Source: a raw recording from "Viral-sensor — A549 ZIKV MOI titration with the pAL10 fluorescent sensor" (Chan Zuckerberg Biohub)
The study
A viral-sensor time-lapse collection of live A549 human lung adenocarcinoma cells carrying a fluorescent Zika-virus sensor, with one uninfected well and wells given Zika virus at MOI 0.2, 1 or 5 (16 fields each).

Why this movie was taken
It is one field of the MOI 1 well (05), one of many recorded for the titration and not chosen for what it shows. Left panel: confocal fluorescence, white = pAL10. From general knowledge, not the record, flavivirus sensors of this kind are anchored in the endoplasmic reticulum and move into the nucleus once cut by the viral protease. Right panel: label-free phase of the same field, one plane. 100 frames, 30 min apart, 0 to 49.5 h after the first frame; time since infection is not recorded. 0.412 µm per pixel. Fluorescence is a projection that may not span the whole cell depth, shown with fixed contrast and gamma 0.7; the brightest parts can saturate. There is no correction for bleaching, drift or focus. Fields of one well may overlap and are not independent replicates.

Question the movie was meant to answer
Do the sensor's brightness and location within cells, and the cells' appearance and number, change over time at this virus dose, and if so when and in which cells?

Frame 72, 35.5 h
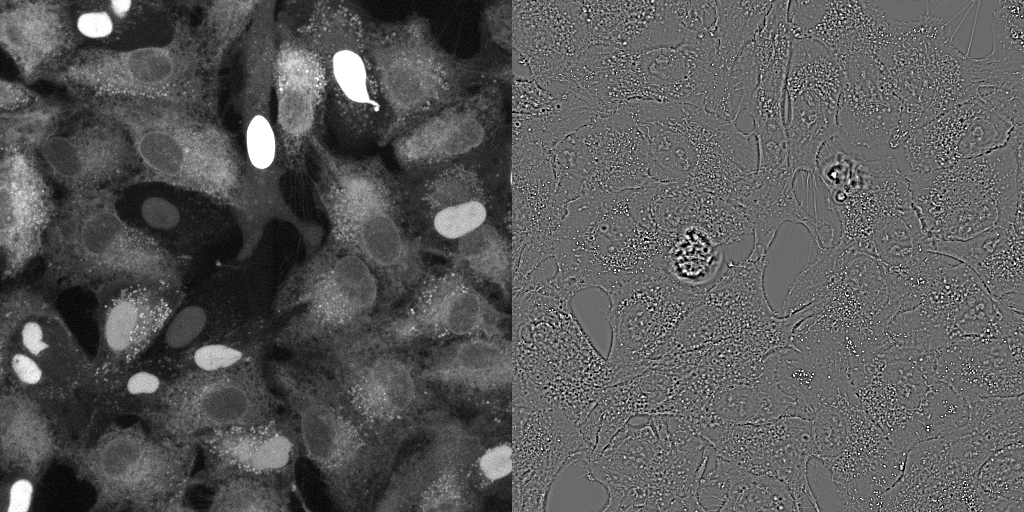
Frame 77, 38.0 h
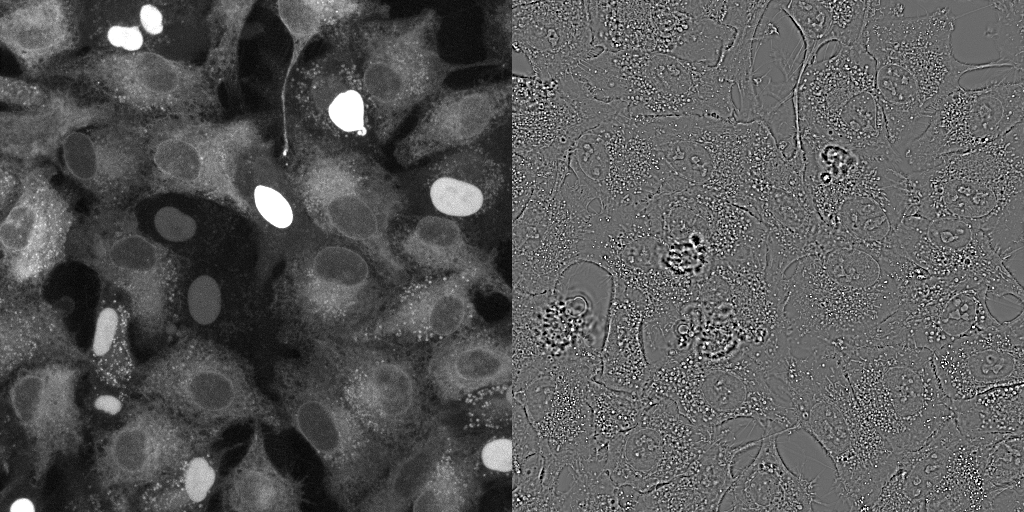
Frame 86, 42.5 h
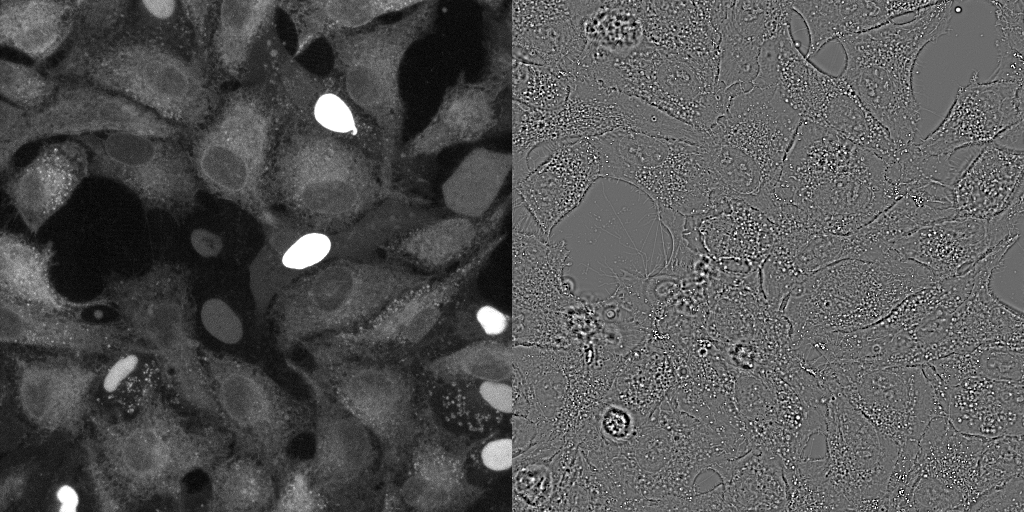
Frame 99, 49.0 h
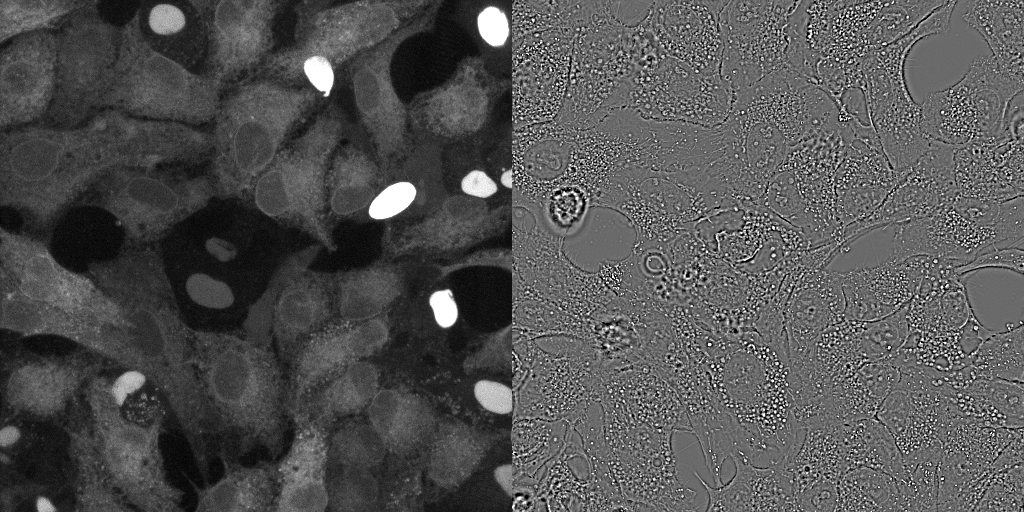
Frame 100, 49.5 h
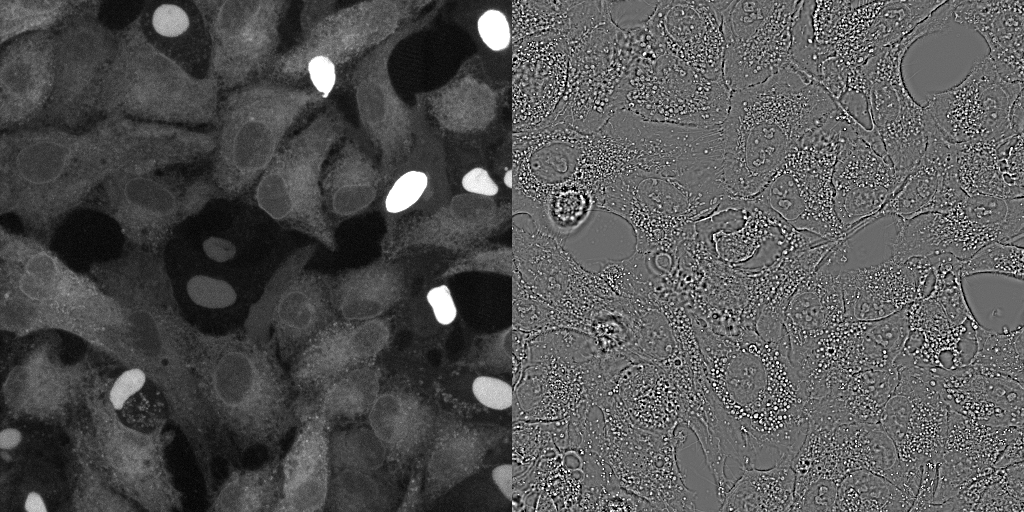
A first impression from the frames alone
A phase-outlined, scalloped ring surrounds the shrunken, slit nucleus and persists for hours. Seen: the nucleus shrinks from about 41 h and shows a dark internal slit. From about 42.5-43.5 h to the end, phase shows a large irregular ring at the same place, with corpse granules strung beside it. The left corpse had moved next to this nucleus by 39.5-41 h. The notes report the shrunken nucleus but not the ring. Inference: it could be a giant vacuole compressing the nucleus, in line with the vacuolating death described for Zika in other cells, a phagocytic vacuole holding corpse material, or slow death with a retracted cell body. The sister nucleus stays smooth.

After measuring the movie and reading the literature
Infected cell shrinks to a walled-off core
In a dish given Zika virus, one cell whose infection sensor had switched on lost about half its nuclear area without rounding up, while its grainy body drew into a sharp-edged core inside a belt of clear pockets; the ring is the border of that core, not a giant bubble beside the nucleus.

The first reader saw a ring around a shrunken nucleus and offered a giant vacuole, a swallowed corpse or slow death. The ring is there, but its inside and outside had been read the wrong way round.

At full resolution the scalloped line encloses the nucleus together with a dense field of granules. The smooth areas lie outside it, as a belt of lobes with a second outline beyond. Fluorescence agrees: the core keeps a weak sensor signal (grey about 24), while the belt drops to 15-18, close to the bare gap next door at about 14.7. So the ring is the border of the cell's own body, drawn in.

Timing in this one cell argues against a vacuole squeezing the nucleus. Nuclear area was 1092 px at 38 h, 855 at 41.5 h when the first arcs appear, and about 590 by 44.5 h, when the belt was largest. The companion stayed near 1300 px. Brightness inside hardly changed, so total nuclear sensor relative to the companion fell from 0.78 to 0.33: sensor was probably lost, not packed tighter. The slit is real and absent from the companion. The corpse was already beside the cell at 38 h and never lies inside the ring.

Another MOI 1 field has two similar cases. In one, nuclear shrinkage repeats (1146 to 651 px, against about 10% in 1-3 reference nuclei), but the nucleus-first order does not: its early 14% fall matches the references' 13%. In the divided pair the pockets lie inside a fluorescent rim, which favours vacuoles; in the main cell, retraction gaps explain the belt equally well. This form is rare: about three cells or pairs among roughly 29 sensor-filled nuclei, counted by eye because the detector missed two of the three cases, and some condensed nuclei lack it. A third MOI 1 field, one dense uninfected field and one MOI 0.2 field showed none by eye. A link to infection is suggested, not shown.

The record does not mention this and has no paper. Zika-infected A549 cells are known to shrink and bleb and to round and detach, and vacuolating death is described for Zika in other cells. I did not find this non-rounding core-and-belt form in print, after few searches. Best reading: in-place collapse of a sensor-positive cell, about 0.8. Death, its programme and the nature of the belt are untested.

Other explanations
1. One giant vacuole whose edge is the ring, compressing the nucleus (first reader): 0.03. Against: the ring's inside is full of granules, contains the nucleus and keeps sensor signal; the clear areas are outside it. The nucleus had already lost about 20% of its area before any ring.
2. Phagocytic vacuole holding corpse material: 0.03. Against: the corpse stays outside the ring in every frame seen, and the granules were there before the ring. For: the two are adjacent from 38 h.
3. Edge of an overlapping cell or floating debris: 0.05. Against: the ring tracks the nucleus, and fluorescence shows the same core. A neighbour's edge may supply the OUTER outline.
4. Ordinary apoptosis as the death programme: 0.2. Condensation fits. Against the classical form: no rounding, detachment or fragmentation up to 49.5 h. No caspase or death test.
5. Focus, projection or phase-reconstruction artefact: 0.03. Against: companion unchanged in the same frames; fluorescence and phase agree.
6. Ordinary crowding or gap closure unrelated to infection as the cause of the belt: 0.2. Controls show smooth oval gaps but no scalloped belt round a condensed cell. For: an irregular pocket also appears in the main movie at upper right beside a cell not counted as a case, and only one dense uninfected field was checked.

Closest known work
Nearest opened: PMC7349056 (passages): Zika in A549; infected cells show shrinkage and membrane blebbing, and RIG-I loss leads to apoptosis. Same: cell line and shrinkage. Differs: no core-and-belt form or single-cell order in the passages read.
PMC9555206 (opened in passages): vacuoles in Zika-infected neural progenitors by electron microscopy; cites Monel 2017 for cellular collapse. Differs: cell type, no single-cell time course; here the pockets are peripheral and of unproven origin.
PMC5470047 (Monel 2017, Zika massive vacuolization and paraptosis-like death): tried, not in the open collection; known here only through PMC9555206 (HeLa, fibroblasts, astrocytes).
PMC9431523 (opened in passages): Zika in A549 at MOI 1; rounding from about 24 h, detachment by about 60 h. Differs: this cell does not round.
PMC9640912 (opened in passages): flavivirus protease reporter moving to the nucleus, live imaging; collapse not described in the passages read.
PMC7697661 (abstract only): Zika-infected neural progenitors with many vacuoles.
Left as new: only the form, a non-rounding core-and-belt collapse, in about three cells or pairs.

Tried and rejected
Fixed-threshold segmentation gave a jumpy nuclear area once the slit opened; replaced by half-height thresholding. Before about 37.5 h the companion's area is unsteady (ratio 0.72-1.16), so those ratios were not used. Automatic flat-patch detection misses narrow pockets, so hand-placed discs were used for intensity; an earlier disc set was partly misplaced on edges and not used. Automatic detection of responders also picks up bright cytoplasm, including 7-10 hits in every control and MOI 0.2 field, and misses known cases; only its gallery was used, sorted by eye. The word sister was not accepted: at 22-31 h the two cells lie apart, and no division joining them was traced. An irregular clear pocket at upper right (45-48 h) was read as a gap and not counted.

